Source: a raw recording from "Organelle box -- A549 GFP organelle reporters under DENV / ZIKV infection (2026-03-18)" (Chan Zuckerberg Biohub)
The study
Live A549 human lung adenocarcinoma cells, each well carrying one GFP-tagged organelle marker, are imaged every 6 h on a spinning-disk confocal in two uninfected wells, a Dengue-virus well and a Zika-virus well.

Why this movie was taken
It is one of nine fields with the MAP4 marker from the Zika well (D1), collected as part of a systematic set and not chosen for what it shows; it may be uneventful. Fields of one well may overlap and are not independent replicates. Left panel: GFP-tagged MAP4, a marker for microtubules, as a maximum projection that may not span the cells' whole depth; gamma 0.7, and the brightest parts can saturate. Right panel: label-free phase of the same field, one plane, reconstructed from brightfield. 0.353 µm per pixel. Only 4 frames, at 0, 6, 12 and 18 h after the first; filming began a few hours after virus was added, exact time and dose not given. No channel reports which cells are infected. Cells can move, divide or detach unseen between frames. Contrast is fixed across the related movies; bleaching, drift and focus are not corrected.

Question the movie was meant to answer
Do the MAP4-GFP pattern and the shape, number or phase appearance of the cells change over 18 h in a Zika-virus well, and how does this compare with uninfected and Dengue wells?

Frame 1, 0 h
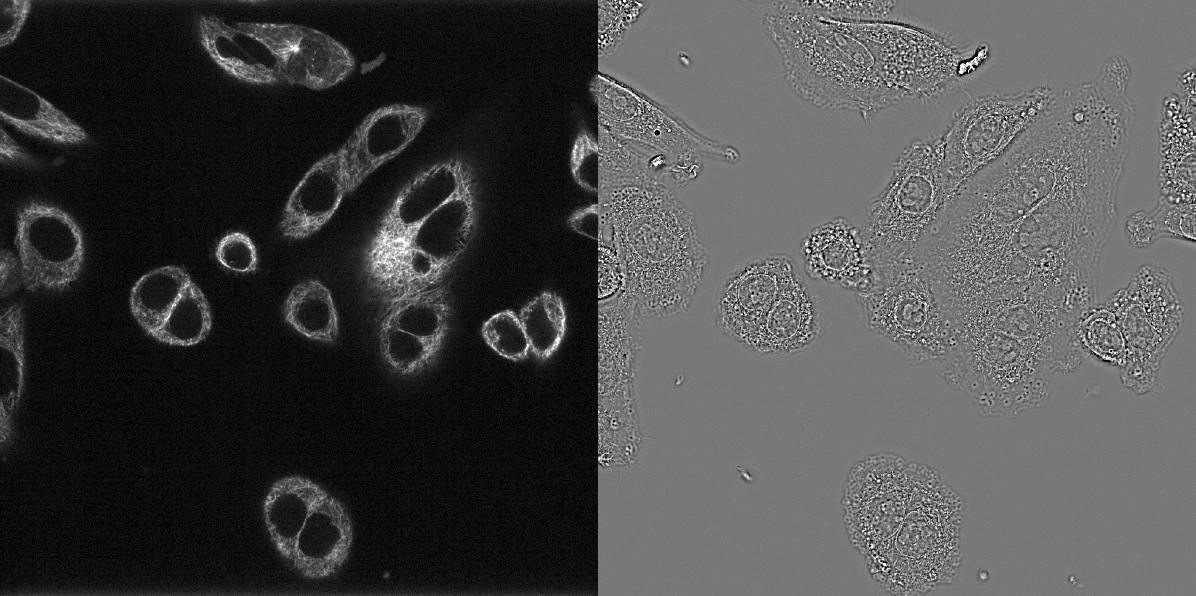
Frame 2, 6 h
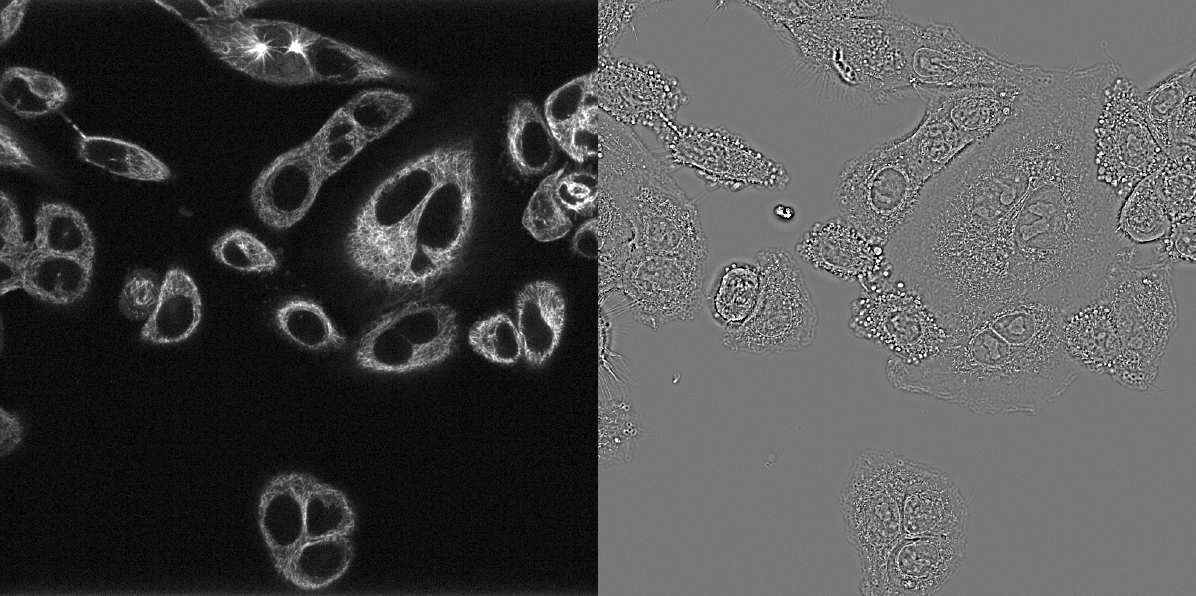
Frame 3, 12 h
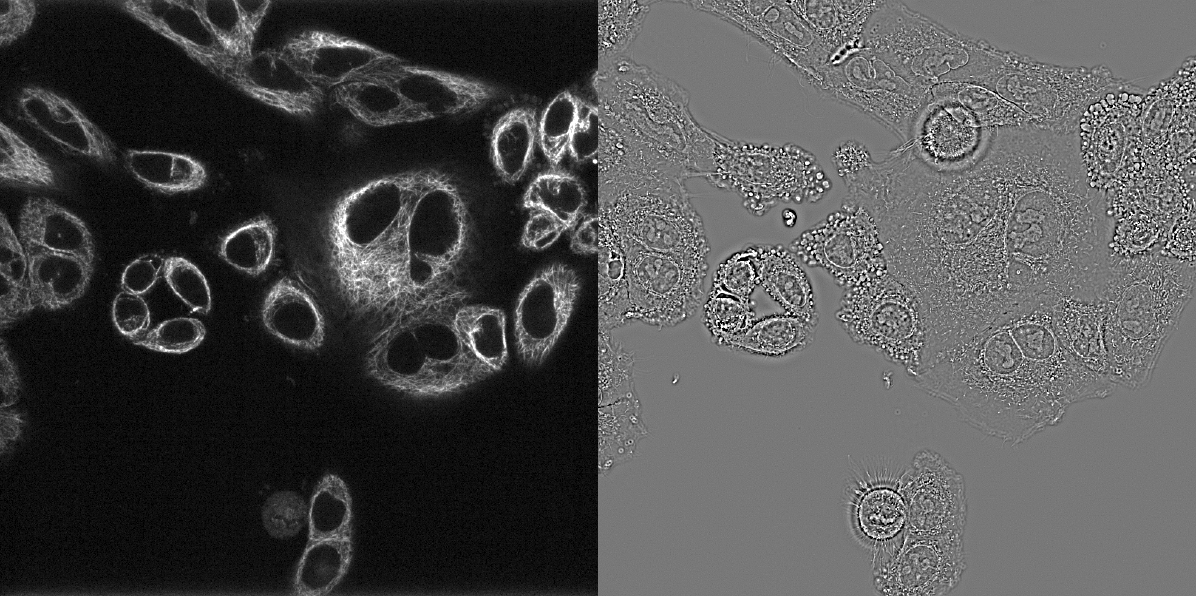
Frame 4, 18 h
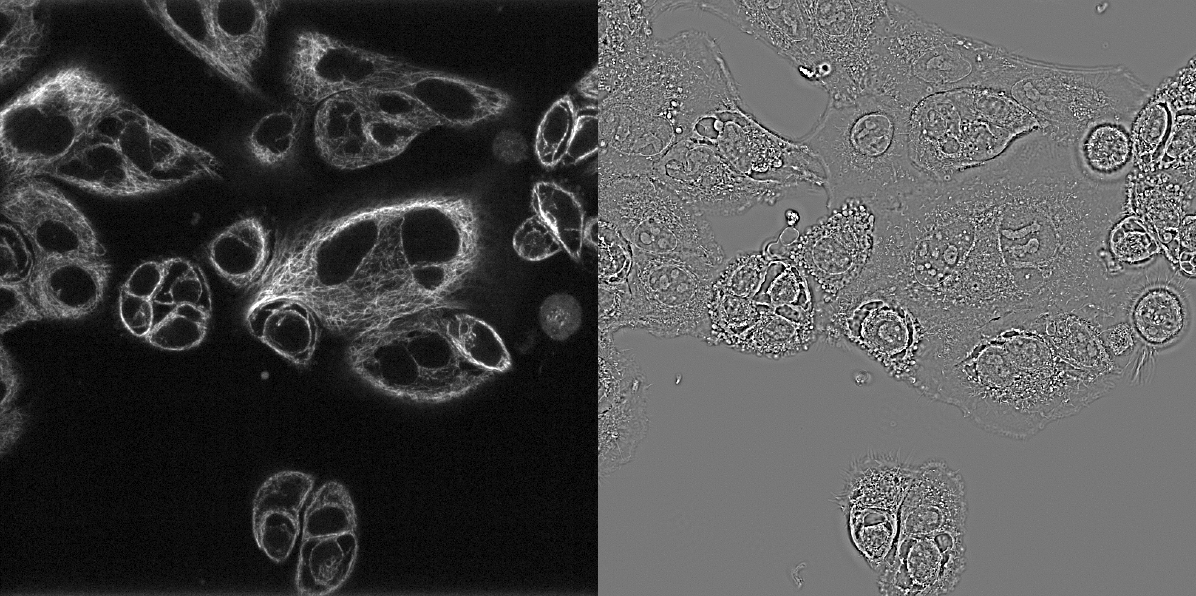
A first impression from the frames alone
MAP4-free, non-nuclear compartments appear late in many smaller cells, while the two large multinucleate cells look largely spared. Seen: at 18 h many smaller cells have several MAP4-free chambers with filaments pushed into rims or thin strands between them, and some match smooth, dark-edged spaces in phase. The large central cell and the binucleate cell below it mostly keep their original nuclear voids. The notes report that the phase change is stronger in two overlapping Zika-well fields than in the uninfected and Dengue fields scored. Known: Zika can swell ER into vacuoles in other cell types. Inference: these are probably vacuoles, and the cell-to-cell difference could reflect which cells are infected, their cell-cycle history, or their volume and thickness. One well per virus leaves a well effect possible.

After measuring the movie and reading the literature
Zika-well cells show clear perinuclear spaces by 18 hours
By 18 hours of filming, 24 lung cells in three fields of one Zika well had clear spaces beside the nucleus where microtubules were missing, against one doubtful cell in three dengue or uninfected fields; this looks like the vacuoles Zika is known to cause in other cell types, but no virus, ER or DNA stain tested that.

The decisive tests cannot be made on this material. There is no viral, ER or DNA label and only one Zika well, so cause and identity remain inferred.

Microtubules normally fill the cytoplasm of A549 cells and leave a dark hole at each nucleus. That picture largely holds early in the Zika field. By 18 h many cells have additional spaces empty of MAP4 and, in phase, smooth with thick edges, beside a nucleus that can still be recognised; filaments are left as rims and strands. In one cell followed by eye, a single nuclear void through 12 h becomes a nucleus with a clear crescent at 18 h. Two channels agree, and a maximum projection tends to fill holes rather than make them, although it may miss part of the depth.

A shuffled, label-hidden count gave 24 affected cells in three Zika fields (9, 7, 8) and one doubtful cell in three others. The scorer had seen the fields, and total cells were not counted. Thick dark phase edges at 18 h cover 1.67 to 2.63% of cell area in Zika fields and 0.62 to 0.64% elsewhere, an order kept under six settings. Some results go the other way. Other wells started higher, dengue at 0 to 6 h exceeded two Zika fields at 12 h, two of four ZIKV_6 quadrants were negative, the mask catches borders and rounded cells, and small MAP4 voids do not separate the wells.

The first reader's details need correcting. The left ring's large hole at 12 h is probably a gap between four cells, and its round chambers are nuclei. The upper spread cell has weak phase support. Of two cells called spared, the binucleate one has clefts along its nuclei and only the large central cell is clear. Sparing of large cells is therefore not supported.

The best explanation is vacuolation caused by Zika, perhaps by swelling of the ER, with microtubules displaced passively. A well effect, macropinosomes and some cell gaps remain open. Among papers opened, Zika vacuolization is described in myoblasts and neural progenitors, and cited for HeLa cells, fibroblasts and astrocytes. Opened A549 work describes caged replication sites and stress responses, not clear spaces, in the passages read. Dengue forms its viroplasm more slowly in another line, which may explain the one negative dengue field.

What is left as new is a live phase and MAP4 view, in A549, of a known kind of effect. Replicate wells stained for viral antigen, ER and DNA would settle it.

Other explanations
1. Nuclei, lobes or daughter nuclei read as chambers: true for the 12 h left ring and probably the upper spread cell; not for smooth thick-edged spaces beside a recognisable nucleus; about 10% as main explanation.
2. Gaps between rounded or overlapping cells: probably true for the 12 h ring hole and perhaps some right-group clefts; poor for crescents inside one MAP4 rim; about 10%.
3. Well effect (medium, health, plate position, phototoxicity) unrelated to Zika: open; about 25%.
4. Macropinosomes or swollen endolysosomes instead of ER: not separable; about 25%.
5. Imaging or projection artefact: under 5%. A maximum projection tends to fill voids rather than create them, but if it misses part of the depth, MAP4 above or below is lost and voids could look emptier. Phase is one plane and thick rounded cells give dark rims. Agreement of the two channels argues against this as the whole cause.
6. Resistance of large multinucleate cells: not supported. Of the two named cells one shows clefts. By eye one large binucleate cell in each of ZIKV_7 and ZIKV_6 looks clear; thinness, focal plane, lack of infection, delay or chance fit equally.

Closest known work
Nearest opened: PMC7508361 (opened passages), Zika in human myoblasts, strong paraptosis-like vacuolization by EM at 48 h. Same: vacuoles after Zika. Differs: cell type, fixed EM, no MAP4.
PMC9555206 (opened passages): vacuoles in Zika-infected neural progenitors; cites HeLa, fibroblasts and astrocytes.
PMC6971992 review (opened passages): ER-derived vacuoles by time-lapse and EM.
Monel et al. 2017, PMC5470047: not in the open collection, known only through those papers, so whether it shows A549 or microtubules is unchecked.
PMC13288479 (opened passages): Zika and West Nile in A549, replication vesicles clustered at the MTOC within a microtubule cage; clustered ER/aggresome, not clear spaces.
PMC8699624 (opened passages): toroidal viroplasm with surrounding microtubules in SNB19; dengue slower (48 h versus 24 h).
PMC9431523 (opened passages): Zika A549 impedance falls and cells round from about 24 h; no vacuoles in passages read.
PMC8265652 (opened passages): early UPR in Zika-infected A549; no vacuole hit.
PMC7697661 (abstract only): vacuoles in infected neural progenitors.
Left as possibly new: live phase and MAP4 view of such spaces in A549.

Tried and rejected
MAP4 void counts: rose in every well and did not separate Zika. Phase cross-correlation for overlap and drift: failed its same-field control, discarded. Edge-strip matching: worked on identical frames, weak across time, overlap undecided. Component filter against rounded cells: hardly changed results and missed some. Searches for A549-specific Zika vacuoles found no direct report; the last search was refused, quota used, so absence in print is not established. Not done: cell denominators, a second scorer, the remaining fields.

